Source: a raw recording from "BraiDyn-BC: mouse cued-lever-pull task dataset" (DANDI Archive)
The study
The database pairs wide-field calcium imaging of mouse dorsal cortex with behavioural measurements over 15 sessions in which water-restricted, head-fixed mice learn to pull a lever after a tone for water. The same mice were also imaged at rest and, after training, under anaesthesia with sensory stimulation.

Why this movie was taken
It is one of many recordings, not chosen for its content, and gives resting-state activity after training day 1. Female VGluT1-Cre::Ai162 mouse, 115 days old, awake and satiated; no tones or rewards, lever free to pull. GCaMP6s in excitatory neurons reports population calcium through intact skull, not single cells. Olfactory bulbs are at top, visual cortex at bottom, left hemisphere on the left. Left panel: blue-excited fluorescence. Right panel: blue minus violet dF/F against each pixel's 25th percentile, -6.3% (black) to +35.7% (white); some vessel signal may remain. Clip 0 to 59.4 s, 199 frames, each averaging 9 raw frames (about 0.3 s). Scale not recorded. Lever pulls: 7.7, 10.6, 28.1, 46.0-46.3, 49.0, 49.6, 53.0-53.2, 53.7, 57.8-58.1 s; lick contact 46.1 s. Load-sensor movement (1 = session average): mostly 0.4-1.8, 4.9 at 10-12 s, 3.7-16.5 at 46-56 s, 0.6 at 56-58 s, 7.4 afterwards.

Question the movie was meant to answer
How does activity across the dorsal cortex vary at rest, where, and does it relate in time to spontaneous movement?

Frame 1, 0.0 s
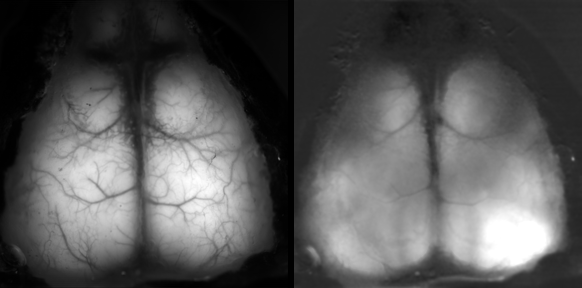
The dorsal cortex of both hemispheres is awake and, at this moment, active almost everywhere but unevenly: excitatory neurons in the right visual cortex have driven GCaMP6s past the top of the dF/F scale (above 35%), while the matching left visual territory stands near 20%. The right patch covers the ground that a flash to the left eye drives in this mouse under anaesthesia, so its visual identity is fairly secure. VGluT1-expressing pyramidal cells carry the sensor, so each patch sums calcium from thousands of cell bodies, dendrites and axons, mainly in the upper layers. Frontal motor areas lie behind the olfactory bulbs, somatosensory cortex behind and lateral to them, retrosplenial cortex along the midline and visual cortex at the back. Callosal, corticocortical and thalamic connections usually make homotopic areas rise and fall together, and arousal and movement shift the whole sheet, so this lopsided start is notable.

Medial frontal, somatosensory and retrosplenial cortex are all raised by about 15-21% on both sides; only anterolateral frontal cortex is quieter (5-8%), and the olfactory bulbs are near baseline. The load sensor is low and the first lever pull is 7.7 s away, so the visual event has no obvious motor partner. It could be spontaneous or driven by input to the left eye; one frame cannot decide, nor show whether it is rising or decaying. The recording now asks which areas fluctuate, and whether those fluctuations precede, follow or ignore spontaneous movement.

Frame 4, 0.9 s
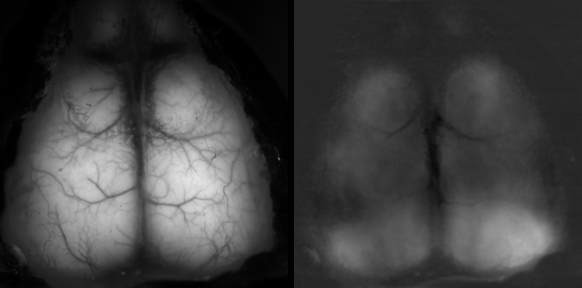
The raised state is collapsing across most of the dorsal cortex, with visual cortex holding out longest, so the first frame caught an event near or past its peak. GCaMP6s signal falls within the first 0.3 s in both hemispheres. The right visual cortex then rebounds at 0.6 s, together with a compact patch in the left lateral visual cortex, before both fade by 0.9 s while sensorimotor cortex keeps dimming. This second pulse is bilateral, though still stronger on the right, which softens the lopsided picture at the start. Shared thalamic or callosal drive is a plausible cause, but eye or light input is not excluded.

The fall and rebound are just as sharp in the uncorrected blue-excited fluorescence (right visual cortex about 28, 10, 19, then 5% above its reference), so they are not made by the blood correction, although the first drop is faster than GCaMP6s usually decays. What lingers over right visual cortex at 0.9 s is different: the uncorrected signal has nearly gone while the corrected one still reads about 20%, so much of it probably reflects blood that flowed in after the activity.

Frontal cortex behaves differently: its medial activity fades by 0.6 s, then a weak rise appears more anterolaterally on both sides at 0.9 s, suggesting a different motor subregion is now engaged. No lever pull accompanies these changes.

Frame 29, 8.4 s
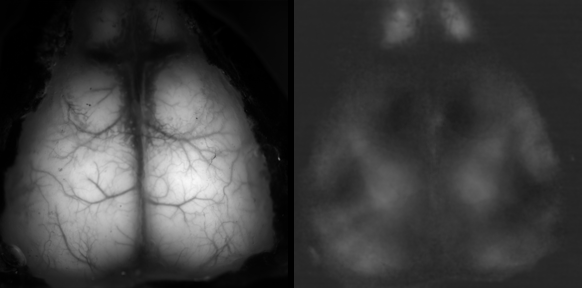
The cortex settles into a low, patchy state and then surges on both sides with the first lever pull. Visual cortex falls to about reference by 2.7 s, returns briefly on both sides at 3.3 s, and is low again when medial frontal cortex and the whisker (barrel) fields rise together on both sides at 3.9 s, with no pull and low load-sensor movement. A right-biased patch then appears in central sensorimotor cortex at 6.0 s. Anterolateral frontal cortex peaks at 6.9 s on both sides (about 10%), 0.8 s before the pull, and has largely faded by 7.5 s. That timing fits motor preparation, but arousal or orofacial movement could also produce it, and one pull cannot decide.

The main response comes with the pull: paired central patches, probably limb or trunk somatosensory cortex, climb from about 5% at 7.5 s to 13-14% at 7.8-8.1 s, joined by lateral and posterior visual areas. Probable forelimb cortex is somewhat stronger on the left (13 against 9%), opposite the right paw used for the lever in this task. Sensory feedback from the pull is therefore plausible, although the earlier right patch shows this region does not need a pull. By 8.4 s the surge is already fading, frontal cortex first.

The olfactory bulbs are raised from 2.1 s while cortex falls, and step up further with the pull, perhaps reflecting sniffing-driven mitral and tufted cell activity. The midline sinus brightens abruptly at 7.8 s, so blood changes contribute to part of the surge.

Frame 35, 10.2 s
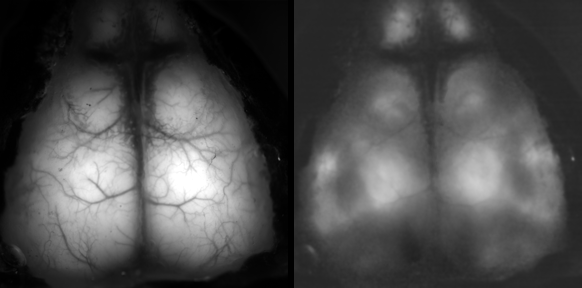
The cortex first drops into a brief, widespread low, then recruits frontal and somatosensory areas in sequence before the 10.6 s pull. By 9.0 s excitatory activity has fallen almost everywhere, leaving only faint central patches. At 9.3 s frontal motor cortex jumps on both sides, more on the right (17 against 11% medially), with right lateral cortex; visual cortex stays low. Lateral foci at the outer edge of the whisker field, probably orofacial or secondary somatosensory, sharpen bilaterally by 9.9 s, and the paired presumed limb/trunk patches climb steeply, from 5% at 9.3 s to about 25% at 10.2 s, to dominate while medial frontal signal holds and anterolateral frontal signal eases slightly.

Frontal activation thus leads the pull by about 1.3 s. The sequence could reflect motor command followed by touch and proprioceptive feedback, with arousal adding drive. In mice making self-initiated lever pulls, limb and motor cortex also change seconds beforehand, and limb somatosensory cortex is generally the most informative area about a coming pull [PMC9671502], so a pre-pull limb rise need not mean the body is already moving. The load sensor is above average at 8-10 s and rises further at 10-12 s, which supports a body-movement link rather than a purely lever-specific one. The olfactory bulbs dip and rebound with the cortex, perhaps as sniffing resumes, weakening the idea that they run a separate course.

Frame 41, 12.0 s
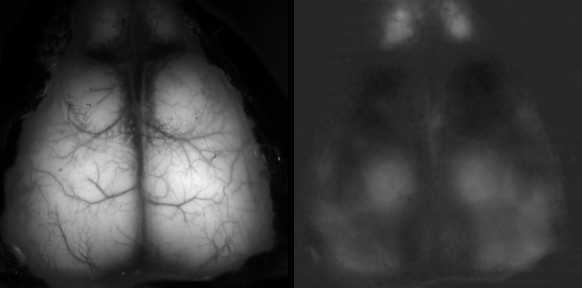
The movement-linked burst peaks around the 10.6 s pull and then collapses from front to back. The paired presumed limb/trunk somatosensory patches are brightest at 10.5-10.8 s (about 30%), after the lateral foci, which peaked at 9.9-10.2 s and are already fading. Most of the limb/trunk climb came before the pull, so feedback from the pull cannot explain the onset; earlier body movement or internal drive is likelier. The patches then fade smoothly to about 10% by 12.0 s, a pace consistent with less firing plus slow GCaMP6s decay.

Frontal motor cortex declines from 10.5 s and reaches or slips just below its reference level by 11.4-12.0 s, while posterior-lateral and visual cortex rises to about 12% and holds from 10.8 to 11.7 s before easing. The frontal undershoot is only 1-2% and is absent from the uncorrected fluorescence, so it says little about reduced firing and probably comes from the blood correction. The midline rise from 10.5 s lies over the sinus, so it is probably partly vascular.

The olfactory bulbs peak together with the limb/trunk patches at 10.8 s and then decline more slowly than cortex. That ties them to the movement bout, perhaps through faster sniffing or arousal, even though they outlast the cortical burst.

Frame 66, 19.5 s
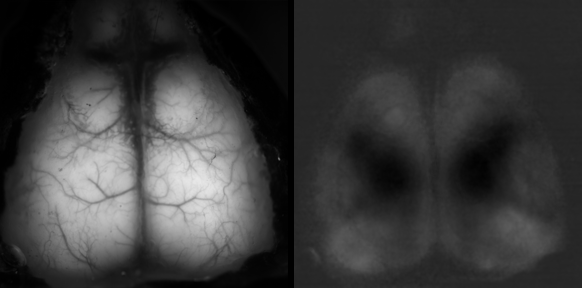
The cortex keeps cycling through large, mostly bilateral states with no lever pull and load-sensor movement at or below average, so gross body movement is not needed to drive them. Corrected signal sinks across much of the sheet on both sides, reaching the display floor in frontal and lateral sensorimotor cortex by 12.9 s and lasting longest on the right at 13.2 s. The uncorrected fluorescence falls only slightly below its own reference there, so blood returning to rest after the burst, through the correction, probably deepens this trough. By 14.4 s signal has recovered in frontal, lateral and midline, probably retrosplenial, cortex. Frontal motor and lateral somatosensory areas then dominate at 15.6-17.1 s, with the left lateral focus finally strongest. This pairing could reflect whisking or facial movement the load sensor misses, or internally generated coupling between connected areas.

By 18.3 s that pattern has collapsed, leaving faint presumed limb/trunk patches. These fall close to the display floor by 19.5 s as frontal and visual cortex rise, so the network reorganises regionally rather than simply dimming. The patches had been only modestly raised (about 7% at 17.7 s), and their neighbours rise at the same moment, so reduced local firing looks likelier than a purely delayed blood response, though haemodynamics may contribute.

The olfactory bulbs are quiet during the frontal-lateral state and rise again at 18.3 s, strengthening the case for partly separate drive.

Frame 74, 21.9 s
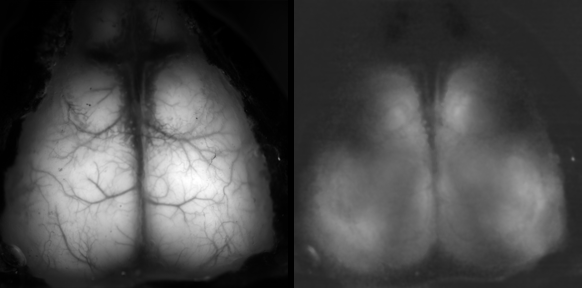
The cortex passes from a visual-dominated state through a brief low into a bilateral medial-frontal and lateral-somatosensory state, with no lever pull and low load-sensor movement. Visual cortex peaks at 19.8 s while the presumed limb/trunk patches recover much of their deficit within 0.3 s. That speed favours a neuronal dip over a slow blood response.

After the sheet dims at 20.4 s, frontal and lateral cortex rise together by 20.7 s. At 21.0 s they form paired foci, joined by probable retrosplenial cortex, as lateral visual cortex falls, more on the right. The lateral foci are probably whisker barrel cortex coupled to medial whisker-motor areas, so unrecorded whisking is a candidate, as is internal coupling.

Activity then broadens backward, refilling visual cortex by 21.6–21.9 s, consistent with corticocortical spread or rising arousal. Anterolateral frontal cortex drops meanwhile, so this is not uniform activation. The olfactory bulbs also fall as cortex rises, again suggesting separate drive, though blood absorption could contribute.

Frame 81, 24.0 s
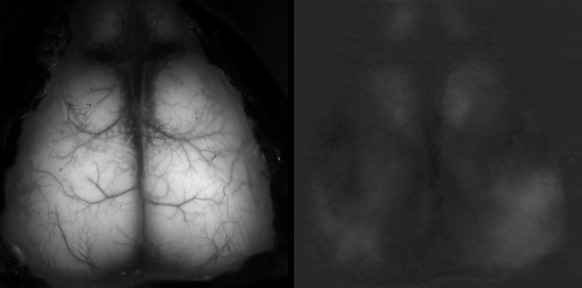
The cortex completes its spread into a nearly sheet-wide active state, then shuts down region by region, with no lever pull and little load-sensor movement. Anterolateral frontal cortex refills on both sides by 22.2–22.5 s, so its dip was brief and the state is closest to uniform then. Probable retrosplenial and medial visual cortex fade first, by 22.8 s. At 23.4 s most visual cortex is low, while frontal motor and lateral somatosensory areas stay raised across a fairly sharp bilateral border, suggesting that visual and sensorimotor networks lose drive separately. Sensorimotor activity then collapses by 24.0 s as right lateral visual cortex, and more weakly a left posterior patch, rises again.

This staggered decline and rebound argue against simple GCaMP6s decay everywhere; shifting thalamocortical or corticocortical drive is likelier, though unrecorded whisking remains possible. The olfactory bulbs recover as cortex falls, repeating their opposite course, while the darkening midline may be partly vascular.

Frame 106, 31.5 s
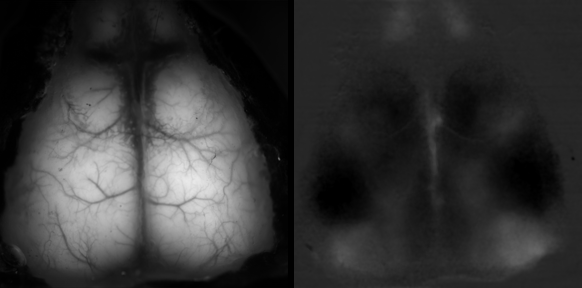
The cortex builds into a near-sheet-wide active state before the 28.1 s lever pull, then falls into the deepest low so far. Visual cortex is active on both sides at 24.3 s and persists on the right to 25.2 s. Left sensorimotor cortex then leads, with probable left forelimb cortex at 6-9% from 26.1 to 27.0 s against 0-2% on the right, joined by paired presumed limb/trunk patches. By 27.6 s frontal motor, visual and lateral somatosensory areas are all raised, with the right lateral focus strongest (16%). As before the 10.6 s pull, the rise precedes the pull, but now with low load-sensor movement. Motor preparation or arousal could therefore contribute without gross body movement.

By 29.1 s frontal and lateral cortex are below reference while posterolateral visual cortex stays active on both sides. At 29.7 s almost all frontal and lateral somatosensory cortex bottoms out together, then medial frontal cortex and the whisker fields rebound by about 7% within 0.3 s. The uncorrected fluorescence falls by about as much, and the rebound is fast, so a bilateral pause in firing is likelier than a slow blood change. Medial posterior cortex alone is faintly raised at 30.3 s, limb/trunk and visual areas return briefly at 30.9 s, and by 31.5 s the whisker fields reach the display floor again as visual cortex recovers. That second dip is also present without the correction, although the bright midline sinus shows some residual blood signal.

The olfactory bulbs rise as cortex shuts down after the pull but dim with most of it at 30.3 s, so their opposite course is not a rule.

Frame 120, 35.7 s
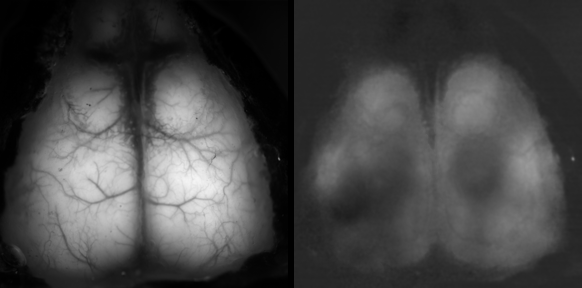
The cortex climbs out of its low in regional steps rather than refilling evenly, with no lever pull and low load-sensor movement. Visual cortex loses its activity by 32.1 s. Frontal and lateral somatosensory cortex rise weakly together at 32.4 s, fade, and leave anterolateral frontal cortex alone at 33.0 s. Medial frontal, probable retrosplenial and lateral somatosensory areas then rise together by 33.6 s, and by 35.1 s the frontal-lateral pattern seen before 21.9 s returns on both sides. Activity again spreads backward by 35.7 s, further on the right, where visual cortex reaches about 10% against 3% on the left. This supports a recurring sequence, driven by internal coupling or unrecorded whisking.

The presumed limb/trunk patches stay low relative to their surroundings at 33.6-34.2 s and again at 35.7 s, especially on the right, suggesting that facial and body maps can be recruited separately. Visual cortex returns near reference at 34.2 s, sinks at 35.1 s and rises by 35.7 s, a speed that favours changing neuronal drive over slow blood signal. The olfactory bulbs darken slightly as cortex rises, while the midline sinus loses its contrast with the surrounding cortex, so a vascular contribution remains possible.

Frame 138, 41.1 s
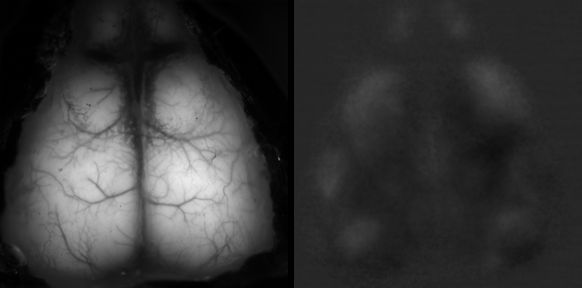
The cortex runs down from its frontal-lateral state by way of two lopsided events, with no lever pull and low load-sensor movement. By 36.6 s the presumed limb/trunk patches have largely lost their deficit while medial frontal and lateral somatosensory foci persist. Activity shifts backward into right visual cortex at 37.2 s, then the left barrel field takes over (about 15%) from 37.5 s. At 38.1 s right visual cortex jumps from about 10 to 32% within one 0.3 s frame while left visual cortex stays low, and by 38.4 s it has already halved. The jump is as large in the uncorrected fluorescence, so it is a genuine calcium event. It repeats the asymmetry at the start, so callosal coupling does not always bind the two visual areas; input to the left eye or local spontaneous drive could explain it.

By 39.3 s the event is gone, and at 39.9-40.2 s the same right visual territory is among the darkest while a left visual patch is now active, reversing the asymmetry. Corrected and uncorrected signals agree by then, so reduced firing is plausible, but blood that flowed in during the event may also dim the earlier part of the fall. Frontal activity moves from medial to anterolateral cortex by 39.6-40.8 s, as it did after the opening visual event, hinting at a recurring sequence. The olfactory bulbs rise slightly as most cortex falls, their more usual course in quiet periods.

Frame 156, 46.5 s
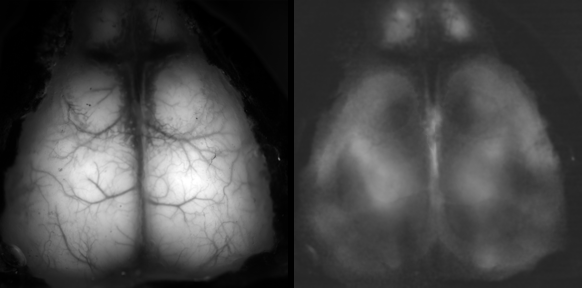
The cortex leaves a patchy, low state and enters a broad bilateral surge around the 46.0 s pull and 46.1 s lick contact. Frontal activity is gone by 42.0 s, leaving posterior-lateral visual patches, stronger on the left; anterolateral frontal cortex flares briefly on both sides at 42.6 s, and by 42.9 s visual cortex and the presumed limb/trunk areas are both low. A compact left sensorimotor focus, probably forelimb, appears at 43.5-43.8 s (6-8%), gains a weaker right partner at 44.1 s and fades by 44.7 s. A small right-paw movement or local spontaneous drive could explain it.

Lateral somatosensory cortex rises first, on the right, by 45.3 s, and the paired limb/trunk patches have risen by 45.6 s, again before the pull. At 46.2-46.5 s they are much stronger, with anterolateral frontal cortex joining while a medial frontal patch stays low. Probable forelimb cortex is clearly lopsided, about 19% on the left and 11% on the right, as expected if the right paw works the lever. Motor drive, arousal, and touch or licking feedback probably combine as load-sensor movement increases. The olfactory bulbs now rise with cortex, fitting shared arousal or sniffing. The sharp midline sinus signal, which leaps at 46.2 s, warns that blood change inflates part of the surge.

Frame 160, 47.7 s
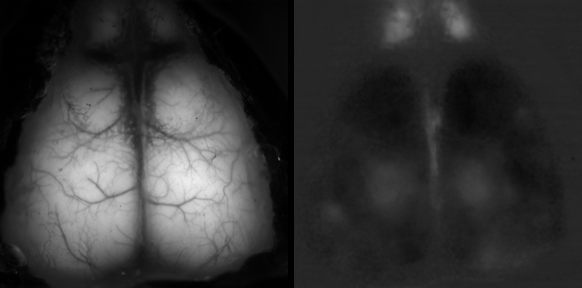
The movement-linked surge ends by 47.7 s, shutting down from front to back much as it did after the 10.6 s pull. Anterolateral frontal cortex is already fading at 46.8 s, while lateral posterior and visual cortex still rise slightly, most clearly on the right. Nearly the whole sheet then loses signal by 47.1 s. The presumed limb/trunk patches outlast their surroundings and remain as faint bilateral islands, with a small left posterolateral focus, probably lateral visual cortex.

Load-sensor movement averages 3.7 over 46-48 s, so above-average movement in this window does not hold the cortex in a uniformly active state, although a 2 s mean cannot show whether the mouse was still moving at 47.7 s. The surge fits onset-related drive or arousal, with touch and proprioception perhaps sustaining the limb/trunk areas.

Frontal cortex drops below reference on both sides about 1.5 s after the pull. Here the uncorrected fluorescence dips too, though less, so a real fall in firing is probably deepened by the blood correction; the persistent midline sinus signal supports some vascular residue. The olfactory bulbs stay raised, again separating from cortex, perhaps through continued sniffing.

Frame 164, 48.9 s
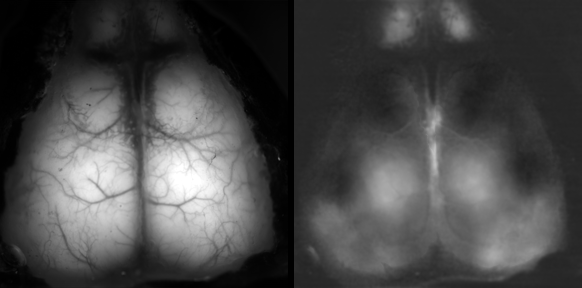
The cortex finishes its shutdown and then launches a second movement-linked surge, this time from the back, just before the 49.0 s pull. By 48.0-48.3 s frontal motor and lateral somatosensory cortex have reached the display floor on both sides, and the limb/trunk islands have nearly gone. Load-sensor movement averages well above normal on either side of this moment, so the mouse may still have been moving, but the 2 s readings cannot tell.

Right lateral visual cortex stirs first, at 48.0-48.3 s. Visual and presumed limb/trunk areas then climb steeply on both sides by 48.6 s, before the pull, and the limb/trunk patches become strongest (about 20%) at 48.9 s, as the pull begins. Ongoing body movement, arousal or preparation for the pull could drive this.

Frontal cortex recovers only partway, to about reference, so a frontal lead like that before the 10.6 s pull is not a fixed feature. The sinus and vessel outlines sharpen with the surge, so blood change probably adds to it. The olfactory bulbs dip slightly with the trough (11 to 8%) and rise again with the surge to 13%, so they follow the same cycle in weaker form.

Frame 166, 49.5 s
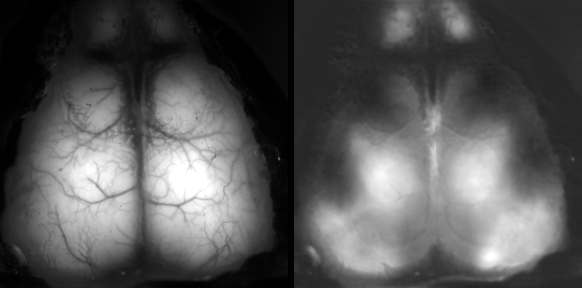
The surge becomes a strong body-map and visual state spanning the 49.0 s pull, with a further pull due at 49.6 s. The presumed limb/trunk patches climb steeply by 49.2 s and more gently by 49.5 s, to about 33%. Unlike around the 10.6 s pull, most of the rise comes with or after the pull (from about 12% at 48.6 s), so touch and proprioceptive feedback could add to movement-related drive and arousal, although slow GCaMP6s kinetics would also prolong it. Activity extends forward and laterally from each patch into probable forelimb sensorimotor cortex, more on the left (19 against 12%), opposite the lever paw. The whisker field, which whisker-pad stimulation maps to this lateral zone in the same mouse, stays low at 4-6%. This again separates the body and face maps.

Visual cortex rises on both sides, with a compact right posterior focus strongest, suggesting a local visual input or an internal event within the shared increase. Medial frontal cortex recovers modestly while anterolateral frontal cortex lags, the reverse of the 46.5 s pattern.

The midline sinus brightens only slightly while the patches gain half again, so blood change looks like a smaller part of this step. The olfactory bulbs hold steady at about 15%.

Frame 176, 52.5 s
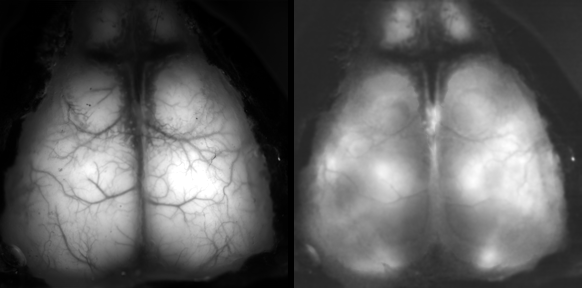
The cortex now holds a broad active state for about 3 s after the 49.6 s pull, unlike the brief earlier surges, so continuing movement can go with sustained activity. By 50.1 s lateral somatosensory cortex has filled in on both sides and frontal cortex is rising, reaching about 18% by 51.0 s, and a bright focus, stronger on the right, appears between the whisker map and lateral visual cortex at 50.4-50.7 s. This rapid recruitment, also clear in the uncorrected fluorescence, favours neuronal drive from movement and arousal, which is strongest on the load sensor at 50-52 s.

By 51.0-51.9 s the limb/trunk patches dominate at 32-36%, leaving a bilateral low pocket within the barrel field, so body and face maps again separate. The right pocket refills by 52.2-52.5 s (to about 30%) while the left stays low (16%), perhaps reflecting left-whisker input or local drive. This precedes the 53.0 s pull but need not be preparatory.

Medial posterior cortex falls, but posterior visual foci persist bilaterally, making a purely right-sided visual event less likely. Sharper lateral vessel edges suggest some blood signal. The olfactory bulbs climb further, from about 15 to 18-19%, in keeping with the vigorous movement.

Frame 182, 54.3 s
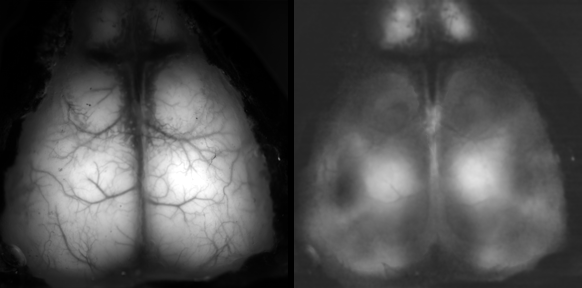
The broad active state contracts onto the body map while the mouse pulls at 53.0-53.2 and again at 53.7 s. The paired presumed limb/trunk patches hold at about 31% on the left and 35% on the right until 53.7-54.0 s as their surroundings dim, then ease to 26-30% by 54.3 s. With load-sensor movement still high, touch and proprioception from moving limbs probably sustain them, although slow GCaMP6s decay also prolongs the signal. Each patch keeps an anterolateral extension, probably forelimb cortex, that is about equally strong on the two sides and shrinks by half from 53.4 to 54.3 s.

The right barrel field loses its refilled activity from 53.1 s and by 54.3 s is nearly as low as the left (8 and 6%), so the sideways difference was brief and the face-body separation becomes bilateral again. Reduced whisker drive or lateral inhibition could explain the sharp border.

Frontal motor cortex declines steadily from 53.4 s, through the second pull, so neither pull nor continuing movement guarantees frontal activation. Posterior visual foci also fade. The olfactory bulbs stay raised near 20%, and the sinus persists, leaving some vascular signal possible.

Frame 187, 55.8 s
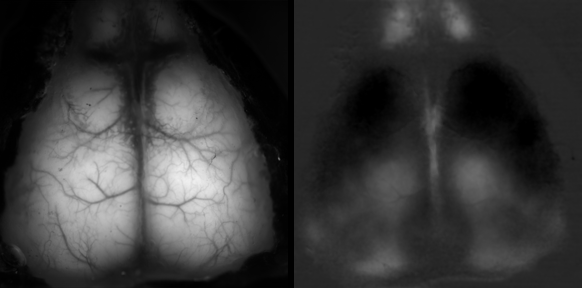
The long active state shuts down from front to back, probably as the movement bout ends. Frontal motor cortex darkens first, reaching reference by 55.2 s and falling below it on both sides by 55.5 s, while the presumed limb/trunk patches hold through 54.9 s and then lose most of their signal by 55.8 s. This repeats the order seen after the 10.6 and 46.0 s pulls, so body-map and visual areas seem to lose drive later than motor areas. Continuing touch and proprioception could explain the delay, with the load sensor falling to 0.6 only in the 56-58 s period.

The left barrel pocket largely blends into its surroundings by 54.9 s, so the face-body separation eases before lateral cortex darkens, more deeply on the right. Posterior visual foci outlast frontal cortex, strongest on the left.

The final limb/trunk drop, from 28 to about 10% in 0.6 s on the right, is steep for GCaMP6s, so some non-calcium change may hasten it. Frontal cortex had been active for only about 5 s, and its fall to the display floor at 55.8 s is mostly absent from the uncorrected fluorescence, which drops to just 2% below its own reference. Activity there has clearly ended, but the depth of the undershoot probably reflects blood changes acting through the correction. The sinus stays visible, and the olfactory bulbs fall from about 20 to 10%.

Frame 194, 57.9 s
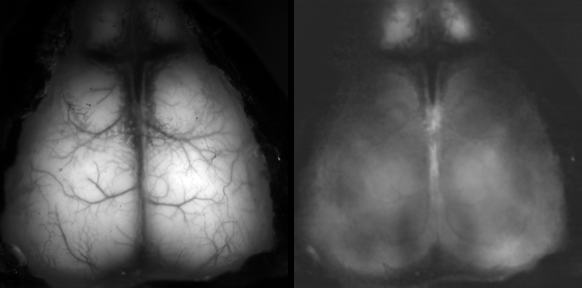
The cortex passes through its post-movement low and launches another broad bilateral surge around the 57.8 s pull. Frontal and lateral somatosensory cortex are darkest at 56.1 s, and the presumed limb/trunk patches have nearly gone by 56.4 s, the left first. Frontal cortex then climbs from the display floor to within about 2% of reference by 57.0 s. In the uncorrected fluorescence frontal cortex is already at or above reference at 56.4 s, so much of this apparent dip and recovery probably belongs to the blood correction rather than to silent and then reawakened neurons.

Right visual cortex stands out from 56.7 s while the left stays low, the same asymmetry as at the start and at 38.1 s, pointing to recurrent local drive or left-eye input. Limb/trunk and surrounding cortex rise on both sides at 57.6 s and strengthen at 57.9 s (16-18%), with frontal cortex weaker. The 57.6 s image averages about 0.3 s and may include the first moments of the pull, so a clear lead cannot be shown here; preparation, arousal or early movement could start the rise, and feedback could soon add to it.

The olfactory bulbs dim with the rest period, then brighten with cortex and renewed movement. The sharp sinus signal at 57.9 s suggests blood adds to the surge.

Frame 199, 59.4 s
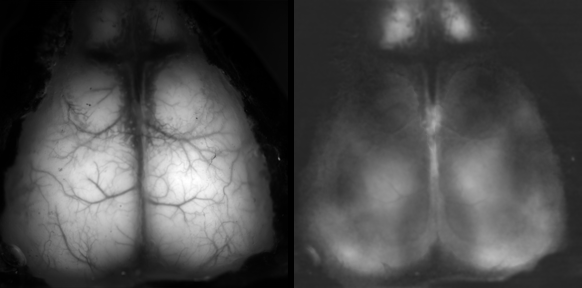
The surge resolves into the same body-map and visual state seen during the 46-56 s bout, as load-sensor movement climbs again. The presumed limb/trunk patches rise steeply on both sides to about 22% by 58.2 s, around the end of the 57.8-58.1 s pull, ease to 12-16% by 59.1 s, and rise again at 59.4 s. Touch and proprioception from the moving body could sustain them, with slow GCaMP6s decay prolonging the signal. Frontal motor cortex rises little and sinks to about reference by 59.1 s, again dissociating it from continuing movement.

The left barrel pocket deepens through 59.1 s, more than the right, so face and body maps separate once more. Right posterior visual cortex peaks near 58.8 s, while a left partner strengthens by 59.4 s, so the right-sided asymmetry seen since 56.7 s narrows. The olfactory bulbs climb to about 20%, as in the earlier bout, and the sinus leaves some vascular signal possible.

Across the clip, movement accompanies strong limb/trunk and olfactory-bulb signal, but large frontal-lateral and visual states also arise without recorded movement.

